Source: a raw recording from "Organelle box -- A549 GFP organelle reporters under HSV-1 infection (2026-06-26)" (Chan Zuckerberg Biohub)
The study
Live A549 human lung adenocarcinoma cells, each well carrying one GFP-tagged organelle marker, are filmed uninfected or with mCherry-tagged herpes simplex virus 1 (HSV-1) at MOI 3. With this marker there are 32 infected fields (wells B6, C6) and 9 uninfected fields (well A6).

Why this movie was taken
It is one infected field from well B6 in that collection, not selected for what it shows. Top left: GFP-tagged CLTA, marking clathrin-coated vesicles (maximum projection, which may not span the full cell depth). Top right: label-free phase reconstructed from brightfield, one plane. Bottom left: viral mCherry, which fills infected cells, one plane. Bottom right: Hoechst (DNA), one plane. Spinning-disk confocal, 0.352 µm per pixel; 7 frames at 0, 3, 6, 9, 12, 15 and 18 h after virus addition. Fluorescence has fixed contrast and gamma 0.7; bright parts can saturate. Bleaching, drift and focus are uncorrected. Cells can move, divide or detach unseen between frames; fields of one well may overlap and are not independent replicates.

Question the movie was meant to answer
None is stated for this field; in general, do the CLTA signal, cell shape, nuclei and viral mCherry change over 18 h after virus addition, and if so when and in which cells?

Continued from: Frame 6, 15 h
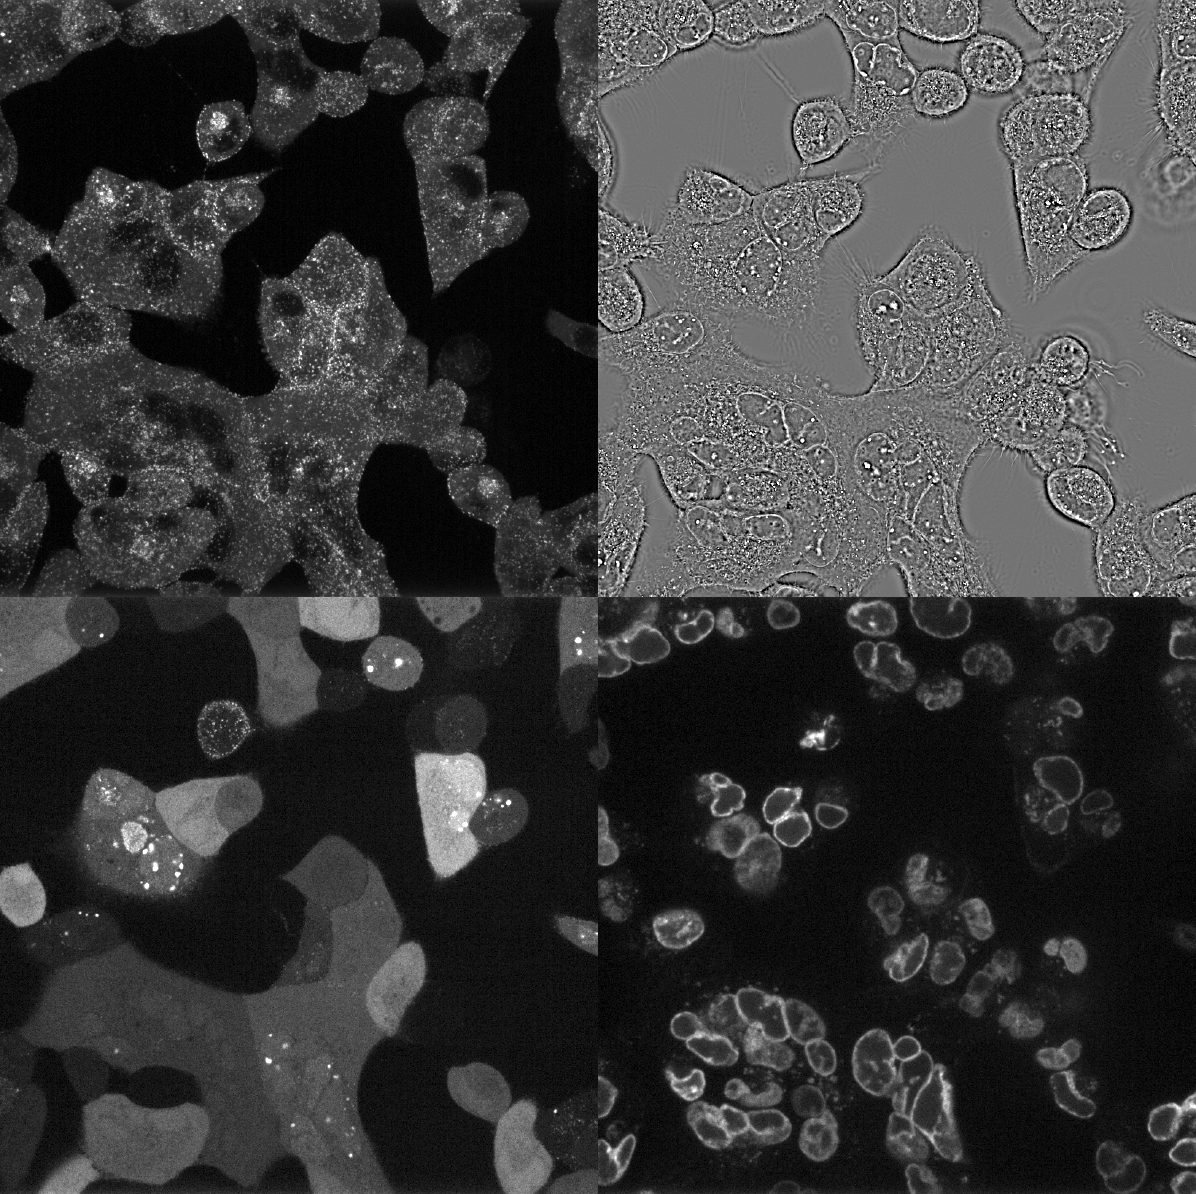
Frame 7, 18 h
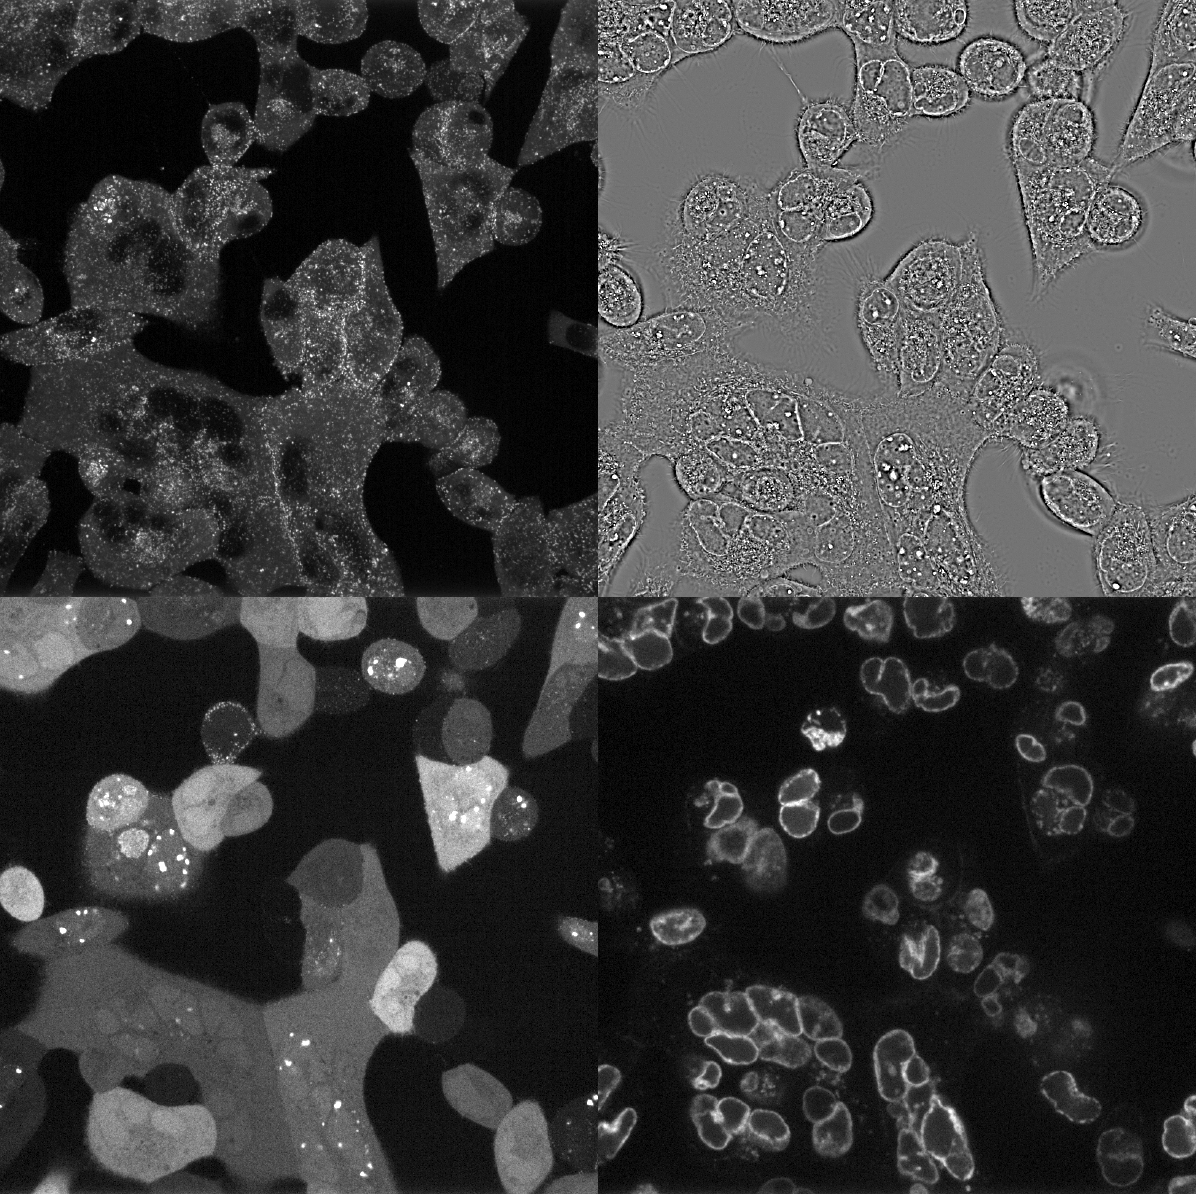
Infection is maturing inside surviving cells more than spreading: the oval cell and a cell that has rounded up beside the gap gain mCherry strongly, although rounding can also concentrate signal in one plane. Bright mCherry puncta multiply in several cells, many of them over nuclei, their identity still unknown. In the two-nucleus cell, the compact mCherry body fills an enlarged chromatin-poor hole in one nucleus, as a replication compartment might, while the other nucleus keeps marginal foci and no clear rim.

The two broad territories still meet at the same mCherry step, lined by CLTA puncta, so an intact membrane probably separates them, although the brighter side now exceeds the other only about 1.3-fold as both fill. Within each, rimmed nuclei now pack face to face without obvious cell borders, strengthening the case for separate syncytia. CLTA puncta gather between the nuclei of the dimmer territory, so clathrin membranes remain organised there, though not as one compact cluster per nucleus.

The small dying cell has lost its bright CLTA cluster, and its mCherry puncta now lie almost wholly along its margin around an interior of weak, even mCherry. If the puncta carry virus, particles could be leaving the cell; bound virions or debris would look similar. Bare areas change little overall, so retraction has slowed, though some cells continue rounding.

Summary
A549 cells use clathrin coats to sort cargo at the plasma membrane, Golgi and endosomes, and incoming HSV-1 gradually takes over these cells. At 0 h the nearly confluent sheet held CLTA puncta and juxtanuclear clusters, some cells were dividing, and there was no mCherry. Narrow gaps opened by 3 h and widened by 6 h, when the first clear mCherry-positive cell appeared; no clear mitosis was seen from 6 h on. By 9 h expression was widespread but uneven, and chromatin rims around dark nuclear interiors became commoner. Expanding viral replication compartments probably cause these rims, as known from other work (PMC6832731). From 12 h, two broad territories with clustered nuclei suggested local cell fusion. At 15–18 h mCherry intensified in many cells, rims became smooth and widespread, and cells rounded or left view, while one small cell's chromatin collapsed, probably in death. CLTA puncta persisted throughout, at about 11 per 100 µm² of cell area, so clathrin assembly probably outlasted the loss of nuclear organisation and cell shape, although still frames cannot show whether endocytosis continued.

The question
Largely yes for mCherry, shape and nuclei. Viral mCherry is absent at 0–3 h, appears in the first cells at 6 h, covers about a quarter of the cell area at 9 h, two thirds at 12 h and about 90% or more by 15–18 h, with large differences between cells; three uninfected fields stay at background. Shape changes from 3–6 h, before most bordering cells show mCherry: bare area grows from 2% to 36%, and two other infected fields, one in another well, also retract. Uninfected sheets instead close to under 2% bare, stay flat and keep dividing, so infection is the likely cause, although they started sparser and come from one well. Strongly rimmed nuclei rise from none at 0 h to about 8% at 6 h and 40% at 18 h, and are clearly commoner in positive cells at 12 h; uninfected nuclei rarely show this, though single-plane focus blurs the onset. CLTA redistributes modestly from 12 h, mainly in the multinucleate territories, without general loss of puncta; this rests on appearance, and a measurement of cluster size did not settle it.

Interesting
1. Two multinucleate territories keep a sharp mCherry step from 12 to 18 h, lined with CLTA puncta, while the difference shrinks from about 1.8- to 1.3-fold. They are probably separate syncytia that do not merge, perhaps because fusion is locally restricted; slow exchange or simply different expression timing could narrow the gap. Some clustering predates them in one multilobed cell. Confidence is moderate. Photobleaching mCherry on one side, a membrane dye, and a virus lacking fusion glycoprotein gB (complemented for entry) would test this.

2. In one two-nucleus cell, mCherry is concentrated inside both nuclei from 9 h. In one it becomes a compact body filling an enlarging chromatin-poor hole; in the other it forms foci along the nuclear margin without a clear rim. Nuclei sharing a cell may progress separately, or the foci may be aggregates. Confidence is low to moderate. Z-stacks with ICP8, capsid and LAMP1 staining would distinguish these.

3. The small dying cell has weak but rising diffuse mCherry, and its puncta trace the nuclear rim at 9 h, scatter through the cell by 12–15 h and line its margin at 18 h. If they carry viral particles, this could be progeny leaving the nucleus and then the cell; bound virions or debris could explain the last stage but not easily the first. Confidence is low to moderate. Capsid labelling, surface staining for viral glycoproteins without permeabilisation, a caspase reporter and denser time-lapse would test this.

